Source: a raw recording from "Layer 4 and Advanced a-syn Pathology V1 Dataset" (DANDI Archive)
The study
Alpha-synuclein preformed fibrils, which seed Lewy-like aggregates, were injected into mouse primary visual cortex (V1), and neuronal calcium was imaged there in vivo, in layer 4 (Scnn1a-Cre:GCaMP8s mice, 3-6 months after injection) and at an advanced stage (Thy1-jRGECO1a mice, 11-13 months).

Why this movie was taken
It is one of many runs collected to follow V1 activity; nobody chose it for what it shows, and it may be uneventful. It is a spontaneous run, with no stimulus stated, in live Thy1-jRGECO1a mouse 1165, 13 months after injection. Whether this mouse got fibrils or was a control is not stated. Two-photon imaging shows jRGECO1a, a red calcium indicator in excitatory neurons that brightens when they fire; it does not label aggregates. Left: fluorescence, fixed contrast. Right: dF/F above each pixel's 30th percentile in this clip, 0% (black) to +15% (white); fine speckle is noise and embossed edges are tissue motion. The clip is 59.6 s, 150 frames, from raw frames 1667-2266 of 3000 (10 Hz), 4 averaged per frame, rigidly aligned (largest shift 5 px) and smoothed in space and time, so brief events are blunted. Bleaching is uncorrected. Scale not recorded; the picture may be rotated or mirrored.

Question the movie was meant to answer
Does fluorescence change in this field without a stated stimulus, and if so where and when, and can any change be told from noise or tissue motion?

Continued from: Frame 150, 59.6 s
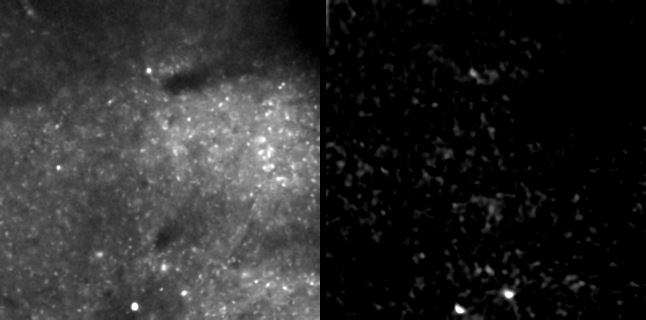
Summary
Excitatory V1 neurons carry jRGECO1a, which brightens when firing lets calcium in and dims within a few tenths of a second once firing stops (PMC6181368). Synchronous input should brighten the intermingled dendrites and axons diffusely, while single neurons should appear as compact flashes. In this movie the neuropil repeatedly brightened and faded within about a second, near 0, 3.6, 8.8, 12.0-12.4, 26.0-26.4, 30.0, 31.2 and, more weakly, 50.8 s, mostly on the bright patch's outer side. Displacement was strong at 0 and 12.4 s, and embossing accompanied those at 3.6, 8.8 and 30.0 s. At 26.0-26.4 and 31.2 s the neuropil reached about 7% while the tissue stayed nearly still sideways and the puncta changed contrast by only about 1% in the steep climbs. Within the bright patch, soma-sized spots flashed at fixed places: one at 8.8 and 12.4 s, another at 26.4 and 30.0 s, and a third at 12.4 s. Two other spots lasted too long for single transients: one beyond the upper vessel, at 8.8-10 s and again from 18 to about 32 s, and one above the lower vessel, which switched on with a tissue jump at 28.0-28.4 s and stayed to the end. Vigorous movement smeared the puncta at 53.6-54.8 s, and the cortex largely settled by 55.6 s.

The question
The movie answers this partly. Fluorescence clearly changes without a stated stimulus, mainly as brief, diffuse rises on the bright patch's outer side, and occasionally around the lower vessel or, by about 2%, across the field at 42.0 s. Spatially coherent rises, as at 30.0 s, exceed the fine speckle seen at 4.4 s. Crescents, embossed vessel borders and loss of the lateral edge show displacement at 0.0 and 12.4 s, and smearing at 53.6-54.8 s is clearly motion. The rises near 26 and 31.2 s are the best candidates for neuropil activity: sideways motion explains them poorly, and a depth shift large enough should have altered the puncta more, though tilt or shading is not excluded. The recurring flashes are the best candidates for firing cell bodies. Each pair came with the tissue displaced in opposite directions along one axis, and when local displacement is corrected such spots brighten far more often than they dim. None is proven without a depth reference, and weaker firing could be missed, since averaging blunts brief events.

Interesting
1. Neuropil rises recur in one region, sometimes after movement begins (26.0, 30.0 s). This could be arousal-linked activity or a repeatable tilt; confidence in arousal is low, partly because in darkness V1 excitatory cells respond little to locomotion (PMC5030095). Recording running and pupil size alongside a calcium-insensitive fluorophore, with depth tracking, would separate them.

2. Many puncta remain in the raw fluorescence throughout, while cell bodies are indistinct. Unresponsive jRGECO1a in lysosomes, as seen in other work (PMC4846379), or age-related lipofuscin could explain this. I am confident they are not mainly firing somata, but unsure of their identity. Spectral imaging, indicator-free littermates of the same age and lysosomal staining would test it; aggregate staining would be needed before any link to alpha-synuclein.

3. The spot above the lower vessel rose within about 0.8 s, by about 7%, and held for 31 s while nothing else in the field stepped with it. Sustained calcium in one cell or neurite is possible, but its start during a tissue jump makes a lasting local change in focus or shading at least as likely. A depth stack at that place before and after such a jump would tell them apart.

